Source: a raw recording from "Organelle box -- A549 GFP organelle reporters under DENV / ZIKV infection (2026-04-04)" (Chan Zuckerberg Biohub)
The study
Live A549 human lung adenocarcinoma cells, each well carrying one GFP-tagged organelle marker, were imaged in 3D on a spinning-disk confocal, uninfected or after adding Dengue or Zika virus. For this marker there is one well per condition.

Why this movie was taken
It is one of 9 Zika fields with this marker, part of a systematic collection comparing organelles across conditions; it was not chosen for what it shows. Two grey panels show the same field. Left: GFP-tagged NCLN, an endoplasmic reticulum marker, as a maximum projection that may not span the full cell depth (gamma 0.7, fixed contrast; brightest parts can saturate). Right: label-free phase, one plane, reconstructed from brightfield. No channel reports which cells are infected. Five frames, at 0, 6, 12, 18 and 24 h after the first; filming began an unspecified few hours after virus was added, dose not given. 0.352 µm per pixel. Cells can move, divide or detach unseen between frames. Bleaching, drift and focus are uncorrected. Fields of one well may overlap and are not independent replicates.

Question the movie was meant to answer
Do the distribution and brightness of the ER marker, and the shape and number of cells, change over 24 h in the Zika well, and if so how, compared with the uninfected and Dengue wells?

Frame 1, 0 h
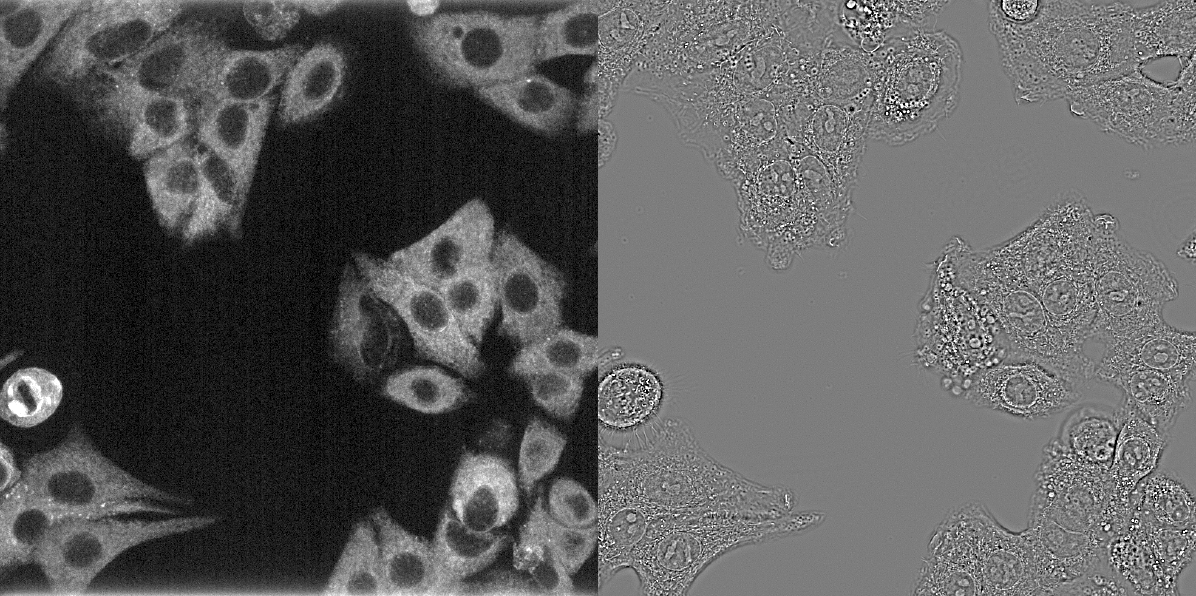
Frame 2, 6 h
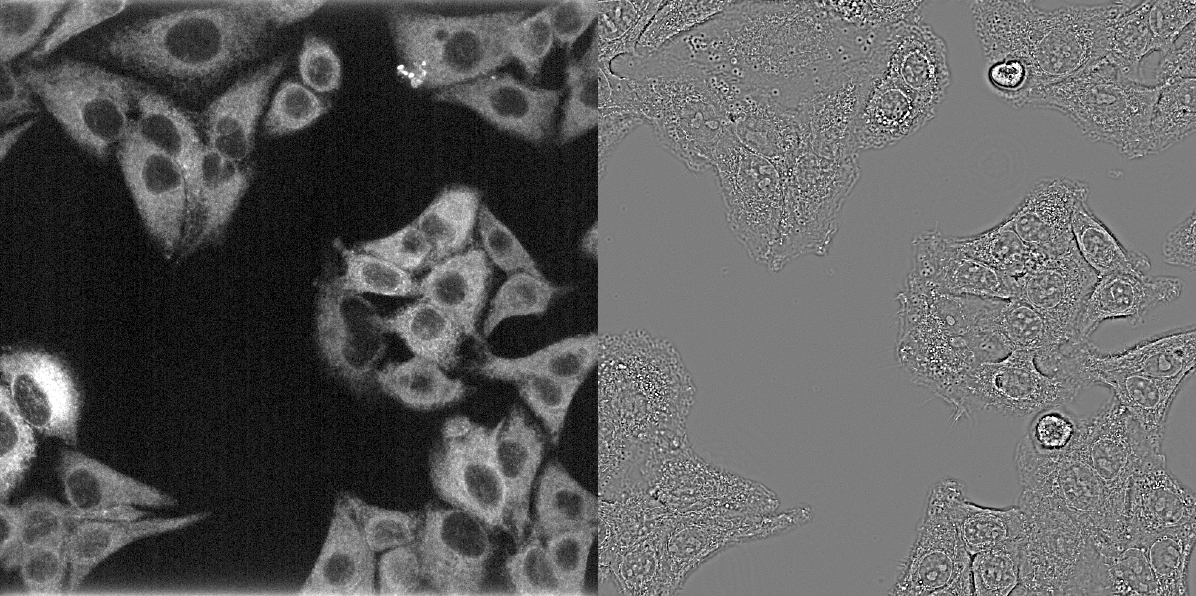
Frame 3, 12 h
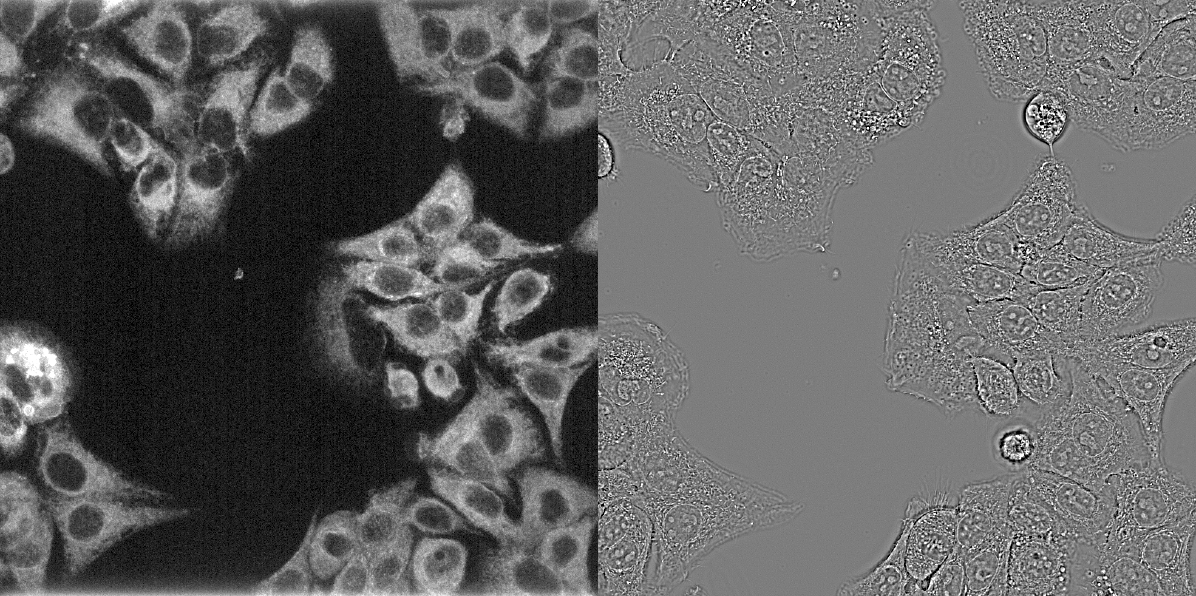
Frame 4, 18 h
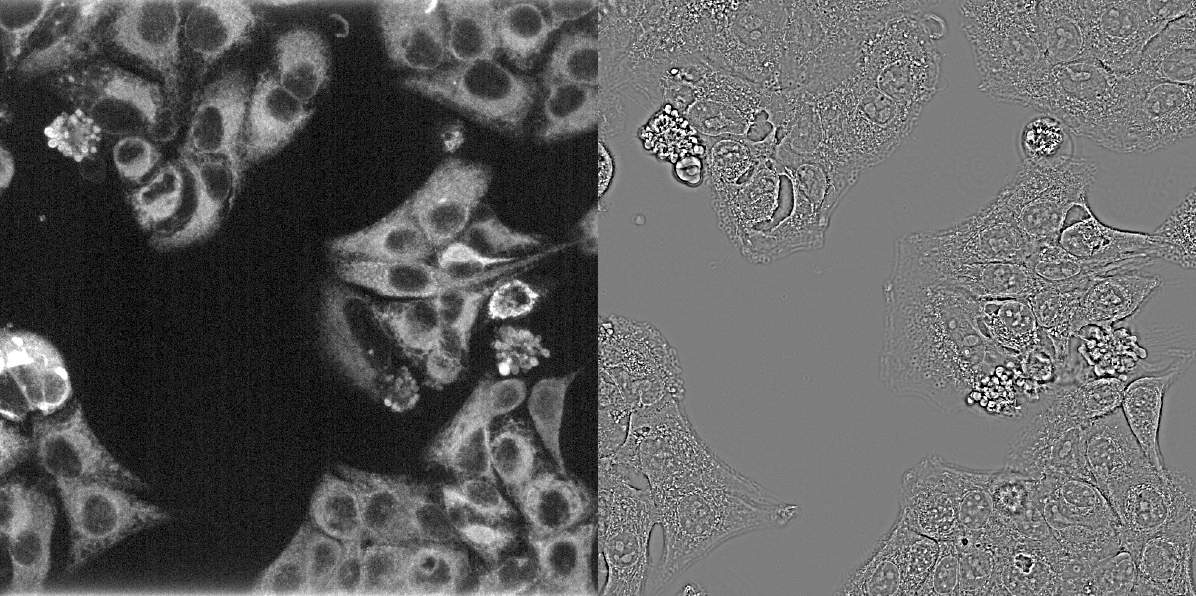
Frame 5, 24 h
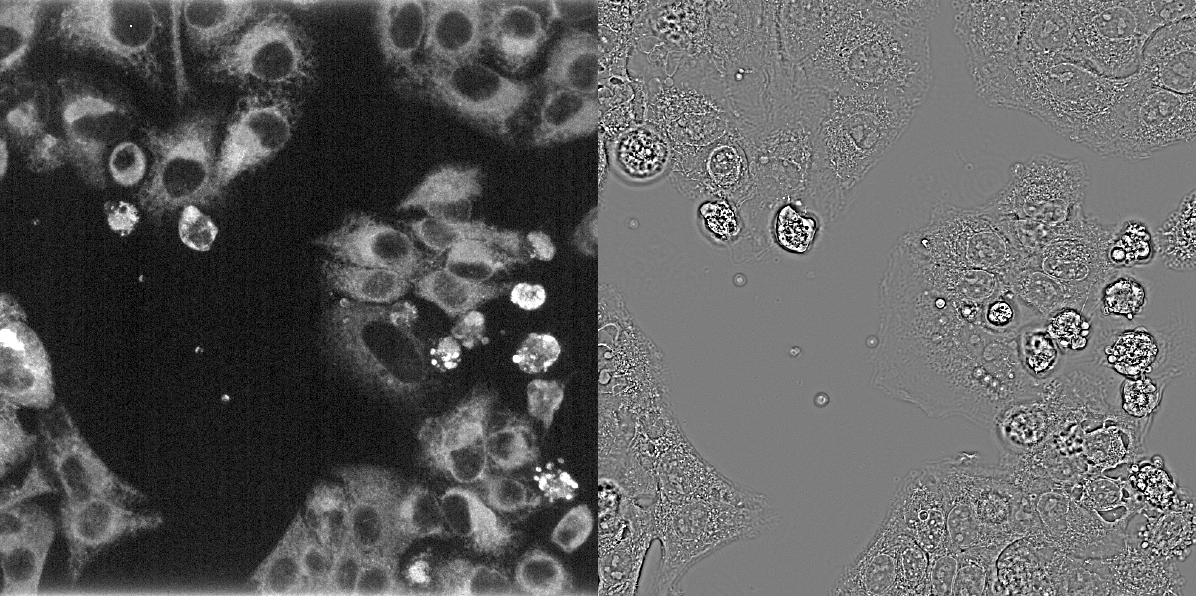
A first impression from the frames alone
The ER is rearranged into a bright beaded ring in a cell that has not yet rounded up and probably later dies. Seen: a cell with fairly smooth NCLN at 12 h is smaller at 18 h, with a bright, coarse, beaded NCLN ring around a still distinct nucleus. Phase shows no rounding or blebbing. At 24 h a compact, saturated body lies at about its place. Inference: ER reorganisation may be an early step toward death rather than a by-product of fragmentation. Viral remodelling, ER stress or early shrinkage could each cause it, and the six-hour gap leaves identity probable only.

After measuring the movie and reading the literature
One shrinking cell with a beaded ER ring
In one Zika-exposed cell the endoplasmic reticulum became a bright, lumpy ring while the cell was still attached, and a rounded, probably dying body lay nearby six hours later; but the cell was already shrinking, and this is a single example among six films.

The tests that would settle this cannot be run here: minute-scale imaging, a caspase reporter, a membrane marker and an infection stain. What remains is one cell in one field at one time point, and the test of order came out against the first reader's idea as far as it goes.

The observation holds. At 18 h a cell on the right side of the central island carries a bright, lumpy ring of ER marker, while phase shows it attached and angular, without blebs. Its marker was diffuse at 6 h and already more uneven at 12 h (0.14, 0.25, then 0.37). The nucleus is less distinct than described (11).

The timing claim does not hold. From 12 to 18 h the hand-drawn phase footprint fell by 26%, and the ER covered the same fraction of it at both times (19), a match that survives equal changes to both outlines (30). Summed linearised GFP is flat from 6 to 18 h as GFP area falls from 363 to 230 µm² (12). The cell contracted and its ER went with it. The ER did become lumpier in fine texture, which contraction alone may not explain; whether that came before or after contraction is unseen.

At 24 h a compact refractile body lies 6-7 µm from the ring's centre (8). Other new bodies lie nearby, so descent is probable only, and death is judged by shape.

It does not repeat: 0 of 5 other movies show a comparable cell (13, 25). In the main field, roughly ten new rounded or blebbing bodies are visible by eye at 24 h (31) and only this one had a ringed cell beside it at 18 h. Sampling could miss a short stage, so this absence is weak. Two results count against distinctiveness: coarse variation as high as the target's occurs in most frames, uninfected ones included, and an uninfected cell with bright, compact, mottled ER inside its outline was still present at 24 h (30). The screen that ranked the target first used absolute texture, which favours bright cells (13).

Could processing have made it? A maximum projection brightens a thicker cell and can overlay ER on the nucleus, so part of the brightness, the flat sum and the filled nucleus may be geometric; gamma and 4.4% near-saturated pixels affect size, not presence, of the lumps. Smooth neighbours in the same frame argue against focus or display effects.

The best account is a contracting cell on its way to rounding, about 60%. The nearest paper opened, PMC10754076 (20), shows Zika concentrating ER in perinuclear clusters, not a ring followed by rounding. What is left as new is a single anecdote.

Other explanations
1. Virus-driven concentration of ER (about 15%). For: Zika well; perinuclear ER clusters and crescents are published (20, 21). Against: ER coverage unchanged (19); a complete ring rather than a juxtanuclear mass; one cell; no infection label.
2. ER beading as a step toward death before shrinkage, the first reader's reading (about 10%). For: lumpy ER within an intact outline. Against: contraction already present by 18 h; of roughly ten new rounded or blebbing bodies in the main field at 24 h (by eye, 31), 1 had a ringed cell near it at 18 h, and none of the three new blebbing bodies at 18 h had one at 12 h. Six-hour sampling could miss a short stage.
3. Reversible contraction, or a thicker cell in a maximum projection (about 13%). For: in uninfected_3 one cell held bright, compact, mottled NCLN well inside its phase outline at 0-12 h, then spread and was still present at 24 h (30). Against: that cell has no clear beaded ring; a refractile body lies near the target's place at 24 h.
4. Frame, focus or saturation artefact (about 2%): neighbours in the same frame are smooth, panels register, 4.4% of pixels near saturation.

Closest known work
Nearest: PMC10754076 (passages opened): live super-resolution of an ER marker in Zika-infected HeLa; ER clusters converge into bright perinuclear compartments. Same: bright, uneven ER near the nucleus in a Zika culture. Differs: compact clusters with viral markers; no ring-to-rounding sequence in the passages read. Left as new: only one A549 cell's ring followed by a rounded body, with infection unknown.
PMC7708840 (passages opened, 21): fixed Zika-infected U87, dense ER crescent overlapping dsRNA; no fate.
PMC13288479 (passages opened, 28): Zika and West Nile in A549; modified ER clusters to one side of the nucleus and delays death; not a ring.
PMC7349056 (passages opened, 29): Zika-infected A549 lacking RIG-I show shrinkage and blebbing at four days; no ER imaging in the passages read.
PMC5713361 (passages opened, 26): review of contraction and cytoskeleton in round and irregular apoptosis; not about ER.
PMC11915877 (abstract only, 23): Japanese encephalitis NS1 concentrates perinuclear ER.

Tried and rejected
ER retracting inside an unshrunken cell: rejected, equal coverage at 12 and 18 h (19, 30). Raised marker expression: not supported, summed GFP flat (12). Coarse variation as a unique signature: failed, commonly exceeded (30). Nuclear lumen area by threshold: failed (25), no figure claimed. Automated death count: not used as a rate; repeats and false positives, including 8 detections in uninfected fields (19). Literature searches for ER condensation before blebbing (16, 22, 27) gave nothing directly relevant; title and abstract searches only.

